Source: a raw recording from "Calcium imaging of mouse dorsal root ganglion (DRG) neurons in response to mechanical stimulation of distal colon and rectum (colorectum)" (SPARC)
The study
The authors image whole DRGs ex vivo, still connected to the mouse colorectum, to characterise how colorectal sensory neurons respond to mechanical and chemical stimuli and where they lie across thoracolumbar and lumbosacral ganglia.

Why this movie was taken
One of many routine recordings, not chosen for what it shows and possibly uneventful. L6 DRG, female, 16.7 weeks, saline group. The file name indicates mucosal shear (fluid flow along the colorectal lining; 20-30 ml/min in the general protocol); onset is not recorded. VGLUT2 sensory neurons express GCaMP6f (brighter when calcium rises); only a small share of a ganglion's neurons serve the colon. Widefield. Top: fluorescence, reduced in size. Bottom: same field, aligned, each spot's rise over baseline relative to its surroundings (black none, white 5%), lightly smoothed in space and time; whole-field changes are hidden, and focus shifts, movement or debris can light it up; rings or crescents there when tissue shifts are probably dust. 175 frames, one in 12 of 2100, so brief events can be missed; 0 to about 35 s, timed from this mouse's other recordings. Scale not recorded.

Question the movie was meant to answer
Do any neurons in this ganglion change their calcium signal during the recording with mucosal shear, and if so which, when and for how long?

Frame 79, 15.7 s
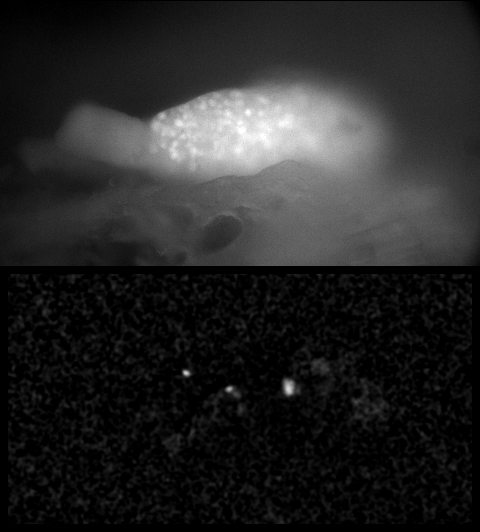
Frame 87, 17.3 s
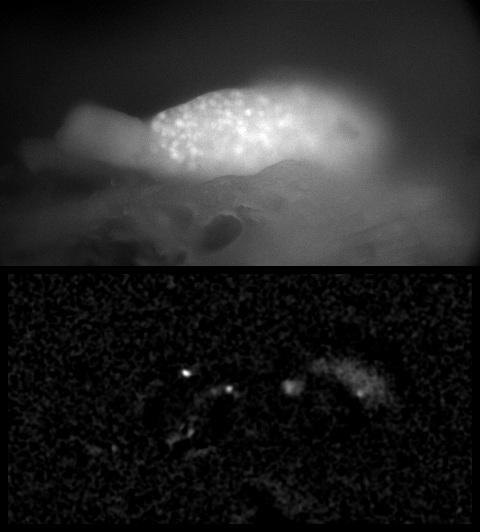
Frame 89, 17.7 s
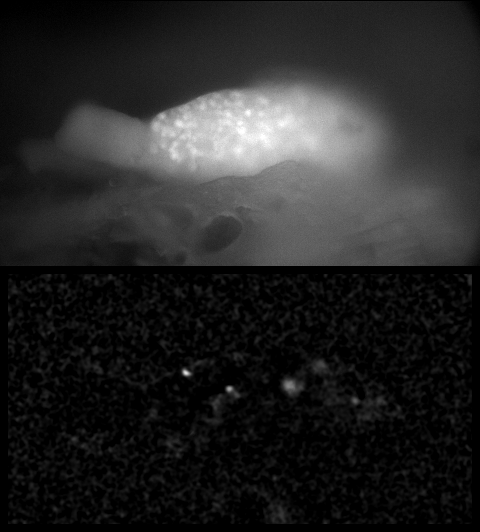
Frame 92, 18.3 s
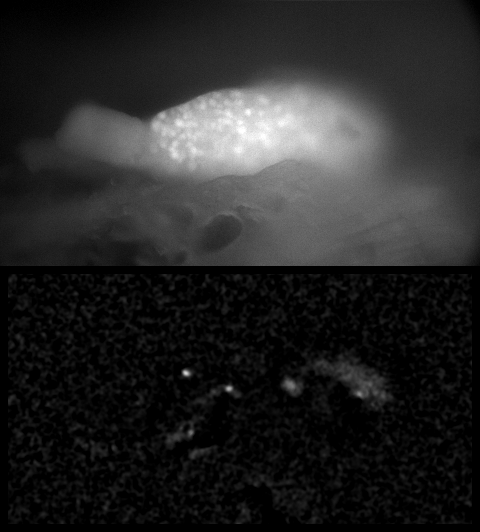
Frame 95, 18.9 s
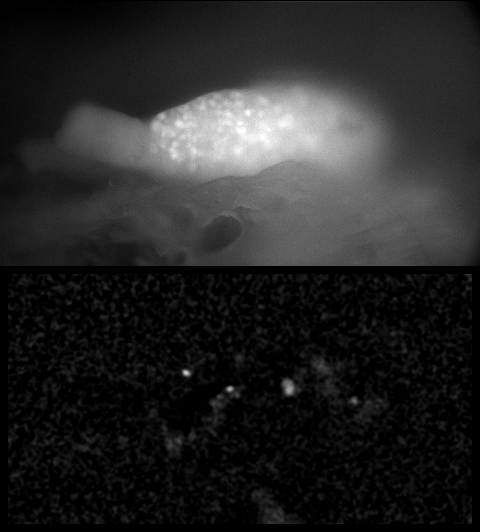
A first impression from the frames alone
One neuron falls nearly silent and restarts twice while its touching neighbour stays active. The smaller soma falls to about 1% at 18.3 s, returns to above 8% from about 20 to 24.5 s, drops to about 4% near 26 s and rebounds weakly near 27 s. The larger soma in contact with it stays near 7% from 17 to 28 s. A focus shift should move both. Simple adaptation to a steady stimulus predicts decline, not restarts. Inference: the smaller neuron's ending may be loaded intermittently, for example by local contraction or uneven flow, or the neuron may be an intrinsic burster.

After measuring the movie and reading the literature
Gut sensory neuron stops and restarts during stimulation
In one of three recordings labelled as fluid flow through the gut, all from one ganglion, one of two overlapping sensory neurons twice fell to a low signal and recovered while the other stayed bright; the cause is untested and similar burst-firing gut neurons are already known.

The claim kept is narrow: in 1 of 3 recordings labelled as mucosal flow, all from one ganglion of one mouse, one of two overlapping neurons twice fell to a low signal and recovered. Tests of its cause could not be run, because pressure, flow and gut-wall movement were not recorded; a substitute test was not significant, and the pattern was absent from both other flow recordings.

Colorectal sensory neurons report wall stretch and mucosal flow. Here two neurons brighten at about 6 s, as tissue begins to move, and fade from about 28 s, as movement stops, probably marking the stimulus. The lower neuron is at 9.9% over 8-12 s, 1.1% at 18-18.5 s, 10.4% over 20-24.5 s, 4.2% near 26 s and 8.2% at 26.8 s. Smaller recoveries also occur. The upper neuron stays between about 9 and 14%, but its final decay is slow (9 s), so short pauses could be hidden; it is level or rising at both deep troughs, which implies activity there.

The sources are resolved in the next focal layer and differ in distension. Three focused somata stay flat, though two distant spots change, and motion and focus explain the lower trace no better than shifted controls. One-in-twelve sampling and size reduction can hide spikes and blend cells, but are unlikely to create seconds-long dips in one source.

Irregular loading of the ending is my first guess (50%): tissue movement changes state around 20 s, and in another flow recording the bout coincides with movement. Against it, the loading proxy does not correlate significantly (p at least 0.35), an equal peak at 17.5 s triggers nothing, and the neuron pauses when the proxy is highest. Ongoing bursting (35%) is suggested by fluctuation before stimulation in another layer, but that fluctuation is partly shared with motion and neighbours, and the neuron was quiet beforehand in both layer-0 movies. One non-repeat, lyr1_3, moved so little that flow delivery is uncertain.

The source paper classes neurons by stimulus; passages read describe no pauses, and its shear traces could not be viewed. The nearest paper opened, a review, already describes burst firing in low-frequency colorectal neurons and contraction-driven afferents. What remains new is one example under flow. Repeated, time-stamped flow trials with intraluminal pressure, with and without muscle block, would test it.

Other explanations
(1) Focus or movement artefact, about 4%. Against: seconds-long changes in one of two overlapping spots, three focused somata flat, R2 not above null. For: two distant spots change at the same times; smoothed regressors reach R2 0.64-0.70, below the null's 95th percentile.
(2) Cross-talk or display subtraction, about 3%. Against: raw-panel traces, three template sets, resolved spots in the next layer. For: NMF gave an upper component that drops at 20-24 s; I attribute this to mixed factors because the raw upper edge stays level, but did not prove it.
(3) Irregular mechanical loading, about 50%; untested, proxy not significant.
(4) Intrinsic or ongoing bursting, about 35%; untested, evidence mixed.
(5) Mislabelled stepped distension: unlikely, since pauses and motion differ from lyr0_2; not excluded.
(6) Monotonic adaptation alone: rejected for the lower cell by its return to 10.4%; possible for the upper.
(7) Mutual inhibition: not needed; r is weakly positive (0.19).
(8) Sampling and size reduction: 1 frame in 12 (about 5 per s) hides single spikes and can alias the tissue oscillation, and reduction blends neighbours; neither is likely to produce dips and plateaus many frames long in one source. Not tested on the full-rate raw file.

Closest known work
Nearest opened: PMC6288476 (in part), a review: muscular afferents are activated by colorectal muscle contraction; pelvic muscular/mucosal afferents respond to low-threshold distension or contraction and mucosal distortion; 'low frequency' colorectal DRG neurons in Hibberd et al. 2016 had low thresholds and tended to fire in bursts. Same: bout-like colorectal DRG firing. Left as new: only one example labelled as flow rather than distension, imaged beside a differently timed responder.
PMC6513768 (opened in part): same laboratory and a similar preparation, four classes, 791 neurons. Differs: passages read do not describe restarts.
PMC7991386 (opened in part): source, as above.
PMC5739434 (opened in part): rat bladder afferents recorded from L6 dorsal roots, firing time-locked to spontaneous contractions (75.9% of A-delta, 10.3% of C fibres in controls). Differs: organ, species, method.
PMC3791392 (opened in part): ongoing stretch-evoked calcium discharge in mouse colonic afferent endings under nifedipine, so contraction is not required. Differs: endings, maintained stretch.
Hibberd et al. 2016 itself was not found or opened.

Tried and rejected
Motion/focus regressors with circular-shift nulls: no excess explanation of the lower trace. Tissue brightness as loading proxy, raw, decay-filtered and smoothed: not significant for lower or upper. Lag analysis: best r about -0.46 with ganglion brightness, broad, uninformative with one main episode. NMF with 2-4 components: mixed the sources, not used. One script failed on array shape, rerun as a check. Not run: full-rate raw data, formal bout detection, a null for the upper trace's motion R2, movies from other mice (limit of five opened).

